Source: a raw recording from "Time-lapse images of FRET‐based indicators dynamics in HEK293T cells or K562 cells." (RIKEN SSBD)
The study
Clustered protocadherins are cell-surface adhesion proteins involved in neuronal self-recognition. FRET indicators of their binding between cells are tested in live human HEK293T cells. Two separately transfected populations were co-cultured: one expresses mouse protocadherin γB2 with the donor mTurquoise2 in extracellular domain EC1, the other γB2 with the acceptor Venus in EC5. Both lack the intracellular domain.

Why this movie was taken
It is one of several acceptor-photobleaching recordings comparing original with optimized linkers, and matched with mismatched pairs; this is a matched pair with original linkers. Confocal, 60x, one plane, 27.6 x 7.2 µm field shown twice: top, cyan, donor (405 nm excitation); bottom, yellow, acceptor excited directly at 515 nm (not a FRET channel). 60 frames, about 1.05 s apart, 0 to 62.2 s. Between frames 10 (9.5 s) and 11 (10.6 s) a full-power 515 nm pulse was aimed at an undrawn 2.8 µm circle, centred about 83% from left and 19% from top of each panel. Donor brightening there would indicate FRET. Lightly smoothed, enlarged to 0.046 µm per pixel; fixed contrast per channel, no drift or fading correction; brightest donor pixels saturate. Temperature unknown.

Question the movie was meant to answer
How do acceptor and donor signals in the targeted circle compare before and after the pulse, and is there evidence of FRET with the original linkers?

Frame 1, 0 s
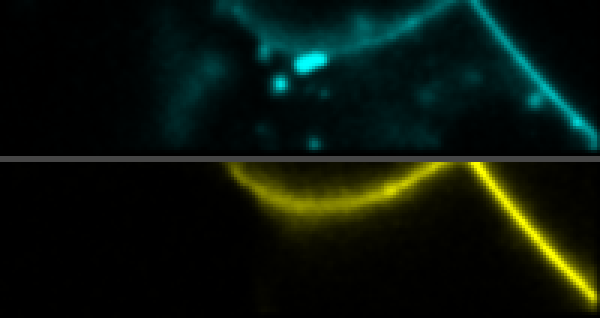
Two HEK293T populations, one carrying donor-tagged and the other acceptor-tagged protocadherin γB2, have formed contacts where the proteins can bind in trans. In known clustered protocadherin structures, matching partners bind antiparallel through EC1–EC4. This should bring EC1 of one molecule, with mTurquoise2, close to EC5 of its partner, with Venus, perhaps within the few nanometres needed for FRET. Without intracellular domains, adhesion rests on ectodomains, and signalling through the tail is absent.

Before the pulse, both proteins are concentrated along the same two boundaries: a thin, straight contact at the right and a broader, curved one, probably tilted relative to the plane. The matching lines fit trans-bound γB2 gathered at junctions, but co-localization cannot show nanometre proximity. Donor-only puncta and faint haze lie between the contacts, so this is probably the donor cell, the puncta being γB2 in secretory or endocytic compartments. A diffuse donor band further left lacks Venus, as expected of membrane without an acceptor partner.

The pulse will strike the upper part of the straight contact. Destroying Venus there should brighten mTurquoise2 if energy was being transferred; the curved contact lies outside the target and offers an untargeted comparison.

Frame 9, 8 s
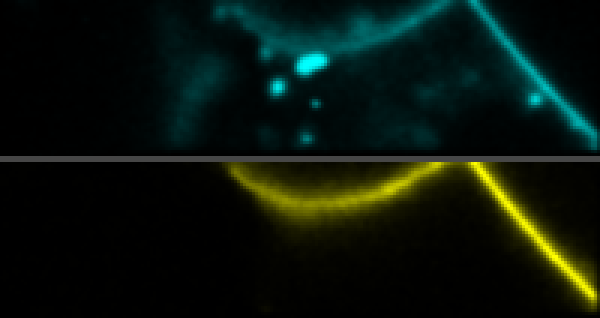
Both γB2 contacts hold steady through this pre-pulse interval, as expected of a settled adhesive interface. Donor and Venus keep the same lines along the straight and curved boundaries, with no obvious loss of either signal by eye. Routine imaging therefore causes little visible bleaching over 8 s, giving a usable baseline for a sudden change in the target.

The donor cell's internal pool is more mobile. The large cluster under the curved contact barely moves, while smaller puncta shift by a few tenths of a micrometre. A faint punctum becomes distinct between them at 7–8 s, and one beside the straight contact sharpens as a bright spot farther down that contact weakens. These are probably carriers jostling or crossing the focal plane; the images show neither fusion nor uptake. None carries visible Venus, so there is no sign of acceptor transfer into the donor cell. The clearest puncta lie outside the target, but one drifting in later could mimic donor brightening.

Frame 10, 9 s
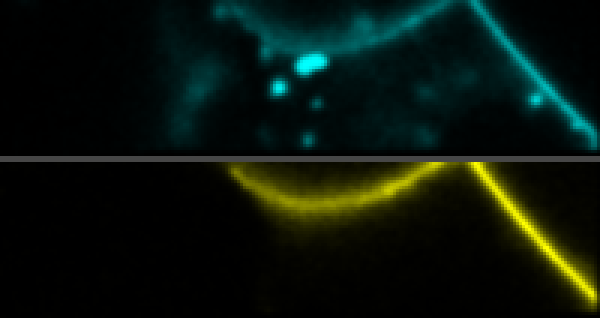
The γB2 contacts do not visibly change in this second, just before the pulse. Along the upper part of the straight contact, where Venus will be hit, donor and acceptor keep the same line and similar brightness, and the untargeted curved contact is just as steady. Both proteins are therefore held in a stable pool at the junction, and a sudden acceptor loss or donor rise in the next frame could be credited to the pulse rather than to a trend already under way.

Inside the donor cell, the large cluster and its neighbours stay within about 0.1 µm of their positions. The small punctum between them is slightly dimmer and more diffuse, no more than the flicker expected of a carrier bobbing through the focal plane. No bright punctum has entered the target, so the risk of one mimicking donor brightening has not materialized so far.

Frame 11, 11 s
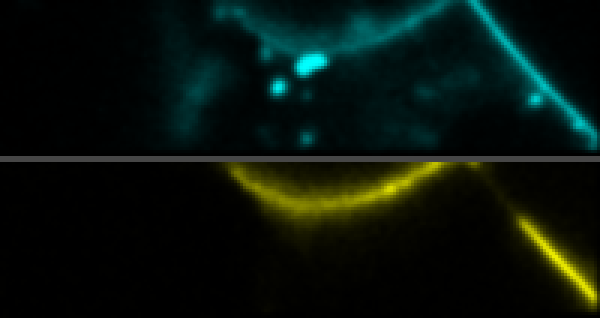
The donor γB2 is released from quenching as its acceptor is destroyed, which is the signature expected of FRET. The pulse leaves about 12% of the Venus along the upper straight contact, and in the same frame mTurquoise2 there rises by about 17%, some fourteen times its pre-pulse scatter. That corresponds to an apparent transfer efficiency near 14%. The rise follows the bleached stretch and dwindles to a few per cent or less along the lower straight contact, where Venus drops by only about 6%, and the curved contact gains less than 2%. A global laser or focus change is therefore unlikely. No donor punctum has entered the target.

Trans-bound γB2 probably brings many donors and acceptors within a few nanometres. Some caution is needed because cyan proteins can themselves brighten by 10–15% after yellow-excitation light (PMC3072413), so a mismatched pair is the decisive control.

The mTurquoise2 line is unbroken, so the junction is intact and only the acceptor fluorophore has been lost.

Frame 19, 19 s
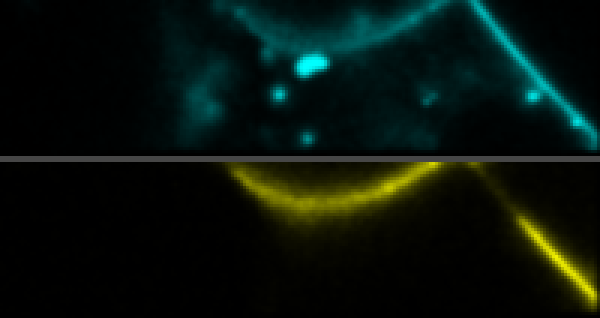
The donor γB2 stays dequenched while its acceptor partners fail to return. Eight seconds after the pulse mTurquoise2 in the bleached stretch is still about 17–18% above baseline, with the lower straight contact changed by only 1–3%. A rise that appears at once and then holds fits lasting loss of an energy acceptor better than passing flicker.

Acceptor γB2 is largely locked in place. The Venus gap is still open and its lower edge has not moved measurably, although the residual trace climbs from about 12% to 16% of its starting level, mostly in the first 3 s. So quick a partial return could be Venus recovering from a reversible dark state or a small mobile pool. Freely diffusing membrane protein would usually blur the edge within seconds, so most of this pool is probably held by trans binding, perhaps with cis clustering.

Donor carriers keep moving: the round punctum beside the large cluster dims and drifts about 0.3 µm away from the curved contact, a faint neighbour disappears, and cytoplasmic haze gives way to a small punctum. None enters the target.

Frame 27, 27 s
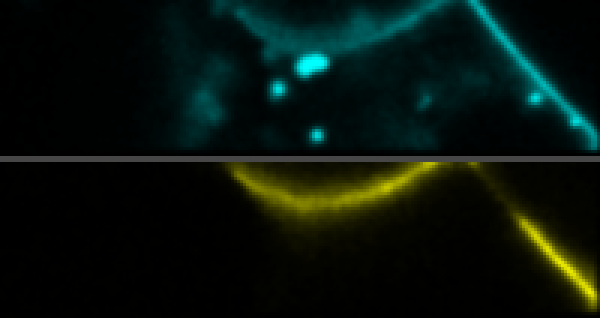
Acceptor γB2 is still barely exchanging along the straight contact 17 s after the pulse. The Venus gap keeps a trace near 16–17% of its starting level, almost unchanged since 19 s, and its lower border has not shifted visibly. The early partial recovery therefore has not developed into steady refilling. This strengthens the case for a mostly immobile pool, probably held by trans binding and cis association, although Venus cannot reveal how mobile the donor partners are.

mTurquoise2 in the gap remains about 17% above its pre-pulse level, as expected if the donors there still lack working acceptors. The flank of the curved contact nearest the straight one has crept back by about 0.15 µm since the pulse, away from the donor cell, so the lower straight contact is the better untargeted reference; its donor signal is within a few per cent of baseline.

In the donor cell, the lowest punctum brightens and shifts about 0.5 µm, mostly after 22 s, with a small reversal at the end. Its neighbour edges back toward the curved contact and then jitters. Such slow, reversing movement suggests confined or tethered carriers rather than a sustained motor-driven run. The puncta remain outside the target.

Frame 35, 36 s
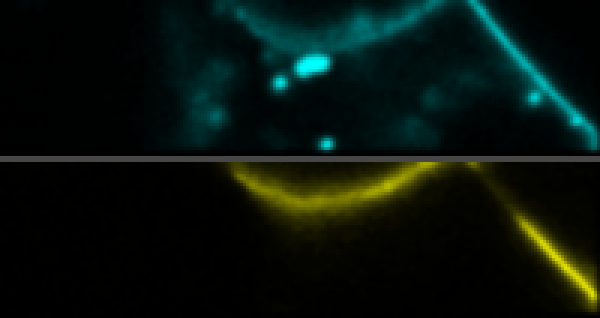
Acceptor γB2 is still not refilling the bleached stretch of the straight contact 26 s after the pulse. The gap keeps its faint Venus trace, and any advance of its lower edge is under 0.1 µm. Unbleached γB2 just beyond that edge is therefore barely mixing in, which further favours a mostly immobile junctional pool. mTurquoise2 through the gap is still about 15–16% above baseline, so donor dequenching persists with the acceptor loss. The slight decline since the pulse could be donor fading or renewed transfer to the small returned Venus pool.

Donor carriers are more active. The lowest punctum creeps until 32 s, jumps about 0.7 µm within roughly a second, then partly backtracks. That speed would fit a brief motor-driven step, so my earlier picture of purely confined carriers was too simple. A faint, elongated carrier slides away from the curved contact and fades into haze, probably leaving focus, while a punctum sharpens within the donor-only band. None carries visible Venus or enters the target.

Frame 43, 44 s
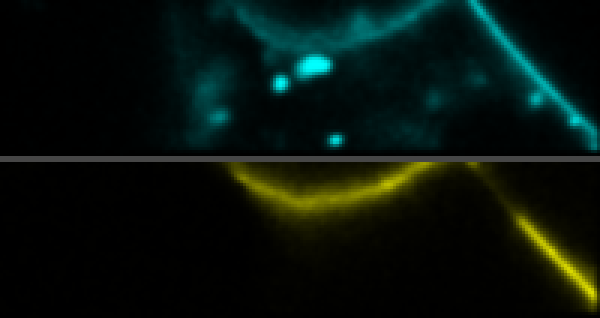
The acceptor γB2 pool in the straight contact is still hardly exchanging, now about 34 s after the pulse. The Venus gap holds only its faint trace, and its lower border has advanced by less than 0.1 µm, so the mostly immobile pool, probably held by trans binding and cis association, remains the best reading. mTurquoise2 in the gap stays about 14% above its pre-pulse level, so the dequenched state persists, a little below its first value. The curved contact is not a still reference: its flank nearest the straight contact has receded from the donor cell by about 0.35 µm since the pulse.

The donor cell's lowest punctum shuttles: it slips back about 0.3 µm between 39 and 40 s, returns, advances further by 43 s, then pauses, for a net shift of about 0.4 µm. Such reversals would fit competing motors or a loosely tethered carrier. The punctum beside the large cluster brightens from about 40 s with little net movement, probably as it comes into better focus. A faint punctum also emerges from haze between the two contacts, roughly 1 µm outside the target, so it does not account for the donor rise there.

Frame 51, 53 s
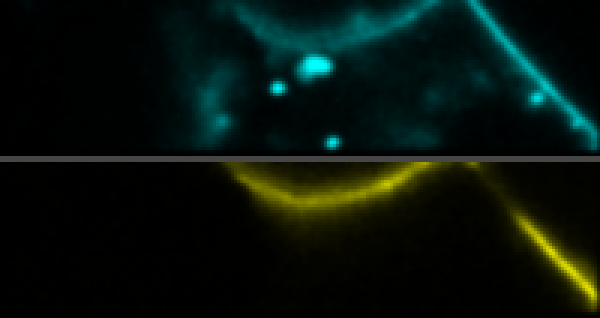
Acceptor γB2 remains locked in the straight contact about 43 s after the pulse. The Venus gap has not refilled, and any softening of its lower edge amounts to no more than about 0.1 µm. Even very slow lateral exchange is thus hard to detect, and a mostly immobile pool, probably held by trans binding and cis association, still fits best. mTurquoise2 through the gap remains about 14–15% above baseline, while the lower straight contact is within a few per cent of its own, so donor dequenching still maps to the bleached stretch.

In the donor cell, the lowest punctum drifts about 0.5 µm by 50 s, then retraces much of that path, again favouring tethering or opposing motors over directed transport. Its neighbour beside the large cluster edges roughly 0.25 µm from the curved contact, then jitters. The faint punctum between the contacts sinks back into haze, and the bright donor spot low on the straight contact dims by about 10% from 48 s and spreads slightly along it without a matching Venus loss. That spot is therefore probably a carrier beneath the membrane rather than junctional γB2. None enters the target.

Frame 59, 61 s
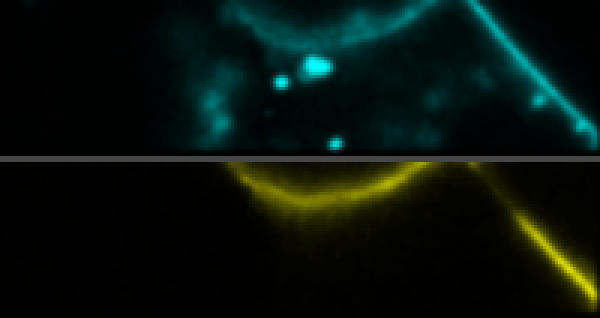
Acceptor γB2 stays locked in the straight contact to nearly the end of the recording. About 51 s after the pulse, the Venus gap still holds only about 17% of its original signal and its lower border has moved by less than 0.1 µm. A largely immobile pool, probably held by trans binding and cis association, remains the best explanation.

mTurquoise2 in the gap is still about 14% above its pre-pulse level, so the jump at the pulse was a lasting step and supports modest FRET with the original linkers. The modest size could mean the fluorophores sit near the limit of transfer or are poorly oriented, or that unpaired donors dilute the effect.

In the donor cell, the punctum beside the large cluster wavers until 58 s, then steps about 0.35 µm toward the curved contact by 60 s, perhaps a brief motor-driven move. The lowest punctum shifts only slightly. The donor spot low on the straight contact has slid about 0.3 µm farther from the target, again without a matching Venus change, as a carrier would. No bright carrier enters the target.

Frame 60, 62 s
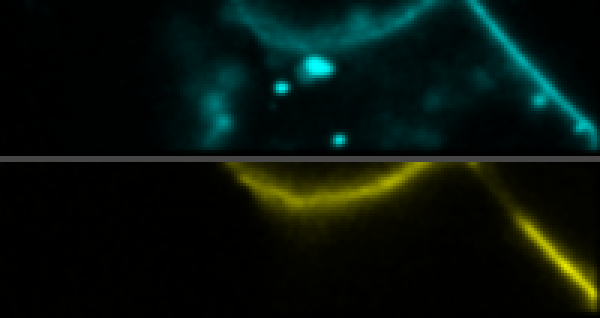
The γB2 junction ends the recording in the state the pulse created, with its acceptor largely gone and its donor brighter. About 52 s on, the Venus gap in the straight contact has not refilled and its lower border is still distinct, so junctional acceptor exchanges very little on this timescale, probably because trans binding and cis association hold it. mTurquoise2 remains continuous through the gap and about 13% above baseline. Acceptor loss with lasting local donor brightening is evidence of modest FRET with the original linkers. A mismatched pair is still needed to exclude direct effects of the pulse on either fluorophore.

In the donor cell, the punctum beside the large cluster moves about 0.25 µm back away from the curved contact, undoing much of its step by 60 s. This weakens my suggestion of a directed motor-driven move and favours a tethered carrier or opposing motors. The lowest punctum shifts about 0.3 µm, while the large cluster stays put.

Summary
Two HEK293T populations carry tagged, tailless protocadherin γB2. Matching ectodomains are known to bind antiparallel between cells (PMC5106212), and here mTurquoise2 and Venus are concentrated along the same two contacts from 0 s. Both signals are nearly flat through the baseline to 9.5 s. The pulse then destroys about 88% of the Venus in the upper straight contact, first seen at 11 s, and mTurquoise2 there brightens by about 17% in the same frame. The donor line is unbroken, so the junction survives and only the acceptor fluorophore is lost.

To 62 s the gap stays open and the donor stays raised, easing to about 14% above baseline. The Venus trace climbs from 12% to about 16% of its starting level within 8 s, then levels near 17%, and the gap's lower border shifts by less than 0.1 µm. Most acceptor is therefore immobile, probably held by trans and cis binding. Venus beyond the target fades by about 10–18%, mostly gradually from imaging, with a small drop at the pulse.

The curved contact recedes from the donor cell by up to about 0.45 µm. Donor-only carriers shuttle and reverse in the cytoplasm without carrying visible Venus.

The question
In the target, Venus falls from a steady level (0–9 s) to 12% at 11 s and is about 17% at 62 s. mTurquoise2 steps up 17% at the pulse, against baseline scatter of about 1%, and holds. The unbleached lower straight contact changes by only 1–3%, and no other contact segment shows such a step. This is evidence of modest FRET with the original linkers, with an apparent efficiency near 14%.

The answer is strong on the donor step and weaker on its cause. Cyan proteins can brighten by 10–15% after yellow-excitation light, and bleached yellow proteins can sometimes become cyan-like (PMC3072413), so a mismatched pair or donor-only contact must show what remains without binding. Other matched recordings with original linkers give similar steps (about 14–23%), while two with optimized linkers give about 50–60% for a similar Venus loss. That dependence on linker favours energy transfer for the larger signals, but does not by itself settle how much of this step is FRET.

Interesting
1. Acceptor γB2 barely refills the gap over 52 s, although it lacks its intracellular domain. Ectodomain interactions alone may immobilize it: in HEK293 cells, tailless γB4 builds ordered zigzag arrays at contacts (PMC11830823). I am confident refilling is slow. The early partial return is ambiguous, since reversible Venus darkening could produce it. Bleaching contact and free membrane, with trans- or cis-binding mutants, would test this.

2. The curved contact shifts between 0 and 62 s while the straight one moves little, and the donor-only band brightens, changes shape and moves inward by about 1 µm. Contacts may differ in tension, or tilted membrane may be moving through focus. Confidence is high for movement and low for cause. Z-stacks with a membrane dye and actomyosin inhibition would help.

3. One donor punctum stays beside the straight contact throughout, while a second spot on that contact slides about 0.3 µm late in the movie and the lowest punctum wanders. The first could be a docked carrier or a membrane fold. Confidence is high for persistence and low for identity. Rab markers, surface-selective quenching and microtubule disruption would distinguish these.

